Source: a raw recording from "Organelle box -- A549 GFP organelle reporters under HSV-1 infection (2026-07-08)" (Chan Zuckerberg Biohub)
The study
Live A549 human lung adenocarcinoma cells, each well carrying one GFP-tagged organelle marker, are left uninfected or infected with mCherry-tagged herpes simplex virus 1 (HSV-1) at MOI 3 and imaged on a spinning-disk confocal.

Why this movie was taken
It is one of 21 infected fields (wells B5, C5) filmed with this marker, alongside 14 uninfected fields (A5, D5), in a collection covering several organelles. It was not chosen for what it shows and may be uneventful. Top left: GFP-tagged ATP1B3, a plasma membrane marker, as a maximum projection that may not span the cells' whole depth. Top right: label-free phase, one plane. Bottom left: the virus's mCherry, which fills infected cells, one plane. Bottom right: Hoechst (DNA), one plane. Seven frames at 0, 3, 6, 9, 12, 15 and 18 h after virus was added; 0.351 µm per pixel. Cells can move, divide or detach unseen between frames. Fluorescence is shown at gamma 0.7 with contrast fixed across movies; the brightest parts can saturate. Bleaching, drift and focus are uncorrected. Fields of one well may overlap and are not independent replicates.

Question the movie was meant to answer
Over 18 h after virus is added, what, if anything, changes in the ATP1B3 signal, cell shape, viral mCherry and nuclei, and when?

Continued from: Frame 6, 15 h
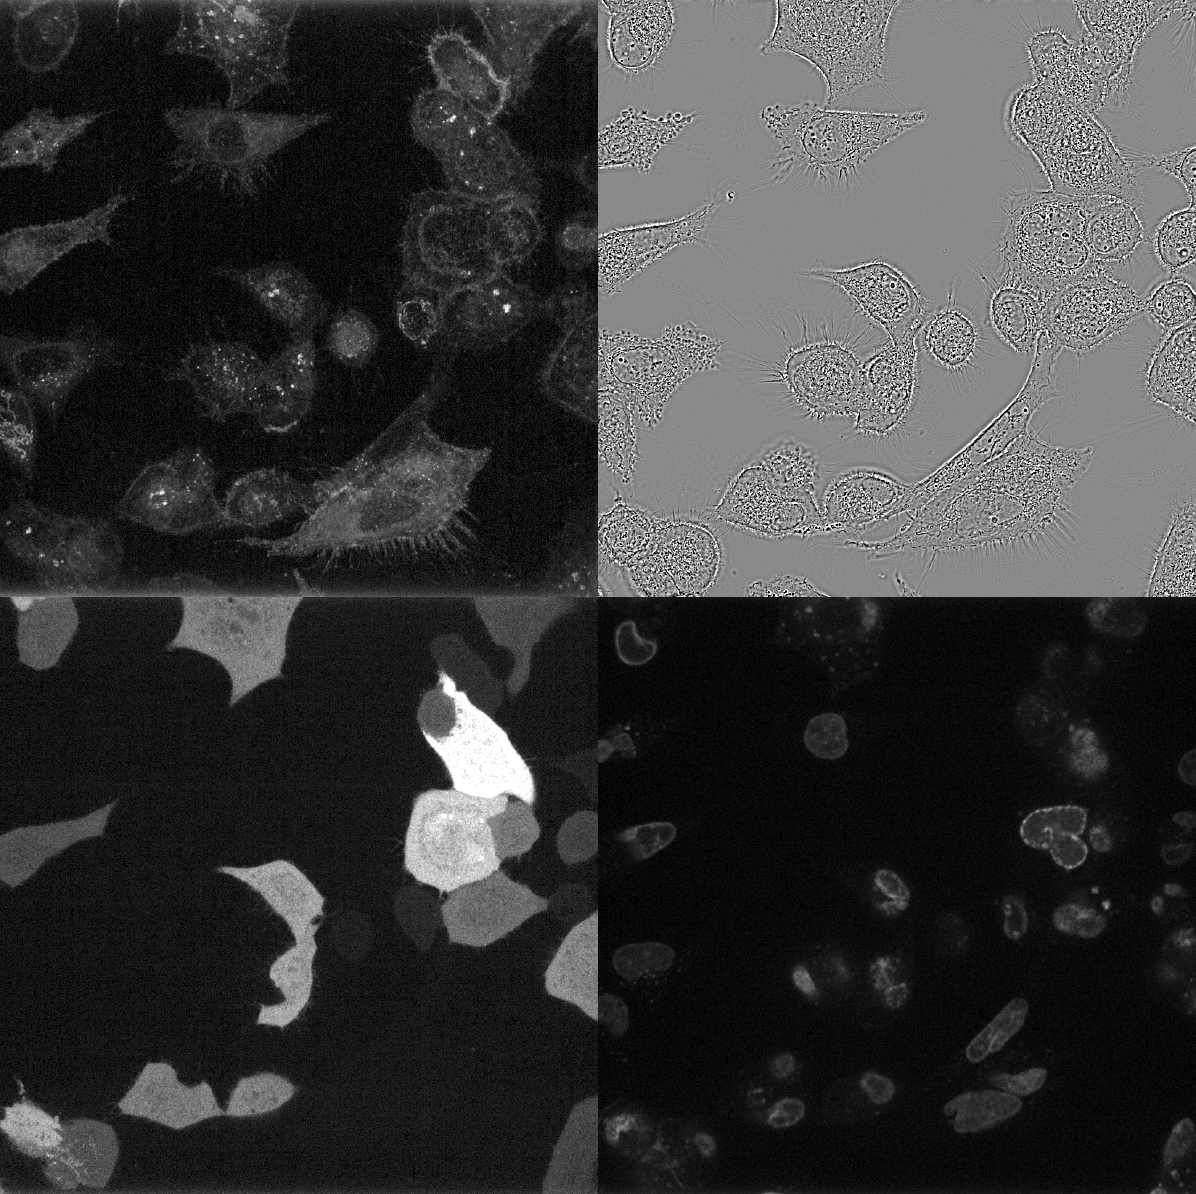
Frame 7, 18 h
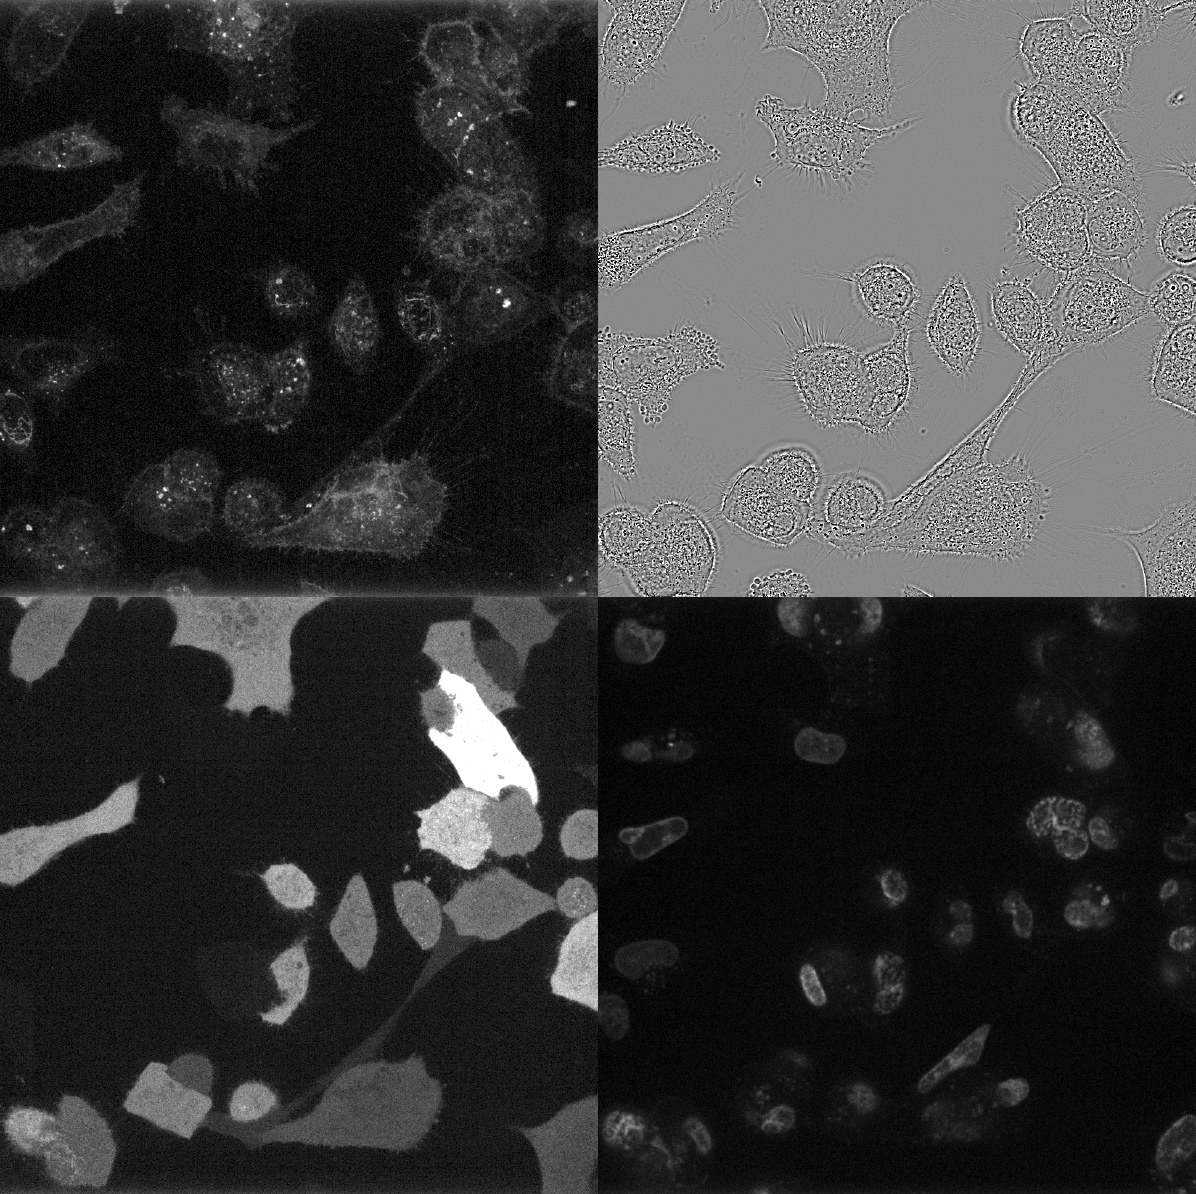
Viral gene expression has now reached most cells, including late responders. The large bottom cell and the thin cell stretched along it turn mCherry-positive, and the two faint small cells brighten strongly. The rounded cell beside the central pair shows a trace of signal, as does the left-edge cell with the ATP1B3 mesh, so their earlier changes probably did reflect infection below detection. Delayed entry, slower expression or spread from neighbours could all explain the lag.

The bottom cell has retracted further, and ATP1B3 there is concentrated in strands and puncta while still marking the edge; some strands lie by the second, smaller nucleus and may belong to an overlapping cell. The teardrop has rounded up, whereas one newly bright small cell has become a spindle, so shape does not track expression simply.

In the right-hand expresser, the lobed nucleus's beaded rim has become speckles across its face, consistent with chromatin broken up by replication compartments, although a shifted focal plane could contribute. That cell has contracted, and its surface looks folded. The blebbed upper-left cell and the cell below the top expresser still lack clear mCherry. Mean cellular ATP1B3 is about 64% below 0 h, against 10–17% in uninfected fields. Bright expressers retain mCherry, so widespread lysis has not begun.

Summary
A549 cells spread on the substrate and join in loose sheets, with the Na,K-ATPase β3 subunit (ATP1B3) at edges and contacts and on internal membranes. HSV-1 expresses its genes in the nucleus, so mCherry reports successful expression rather than entry. At 0 and 3 h no cell had detectable mCherry, although some had contracted by 3 h. The central teardrop cell led at 6 h, with three fainter cells. Eight cells were clearly positive at 9 h, about nineteen at 12 h, about twenty-three at 15 h, and most by 18 h. From 6 h, cells lost contacts, rounded and retracted onto fibres, often before their mCherry appeared; the share of the field with clear ATP1B3 signal fell from about 0.82 to 0.42. One heavily blebbed cell lifted off by 12 h. From 9 h, nuclei of expressers developed dim interiors with chromatin at rims, then in patches or speckles, probably as replication compartments displaced it. ATP1B3 dimmed and shifted from broad membrane signal and haze towards bright internal clusters, while remaining at many edges. Bright expressers showed no widespread lysis by 18 h.

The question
The movie answers most of this. Viral mCherry is clearest: it is absent at 0–3 h, first detected at 6 h, then spreads asynchronously through 18 h. Contraction begins in a few cells by 3 h, and rounding and separation become widespread at 6–9 h. Three uninfected fields instead kept spreading until cells covered 92–98% of the field, and other infected fields in this well and another contracted in the same way, so the field-wide change goes with infection, although any single early contraction could be motility. Chromatin rearrangement is clear by 9 h in the cell below the teardrop and in the lobed right-hand nucleus, which enlarges until 15 h. Mean cellular ATP1B3 fell about 25% by 6 h, 50% by 12 h and 64% by 18 h, against 10–19% in uninfected fields from 6 h onward, so bleaching explains only a small part. Clusters are prominent from 9 h. Cells without mCherry dimmed about as much as expressers, which fits infection below detection or an indirect effect. Lower synthesis, faster turnover and shape change cannot be separated here.

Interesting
1. Onset and strength of expression separate. The teardrop leads at 6 h, but a right-hand cell first seen positive at 9 h is already brighter by 12 h and saturates by 15 h. Genome number or host-cell state could set output. The observation is strong, the cause unknown. Track single cells across MOIs and count viral genomes by FISH.

2. Some cells look altered without clear mCherry: the blebbed upper-left cell and the angular cell below the top expresser remain negative at 18 h. They may be uninfected, abortively infected or responding to neighbours. Uninfected fields show no such field-wide change, but that does not tell these apart. Confidence is low. Stain for incoming genomes and ICP4, and test medium from infected cells with virus removed.

3. ATP1B3 forms a coarse mesh of strands in a small right-hand cell at 15–18 h, while its mCherry rises from faint to clear, and in a left-edge cell whose mesh appears by 15 h, before a trace of mCherry at 18 h. This could be folded surface membrane during rounding or remodelled internal membrane. The pattern is clear, its location uncertain. Take z-stacks with surface-only antibody labelling, ER and Golgi markers.

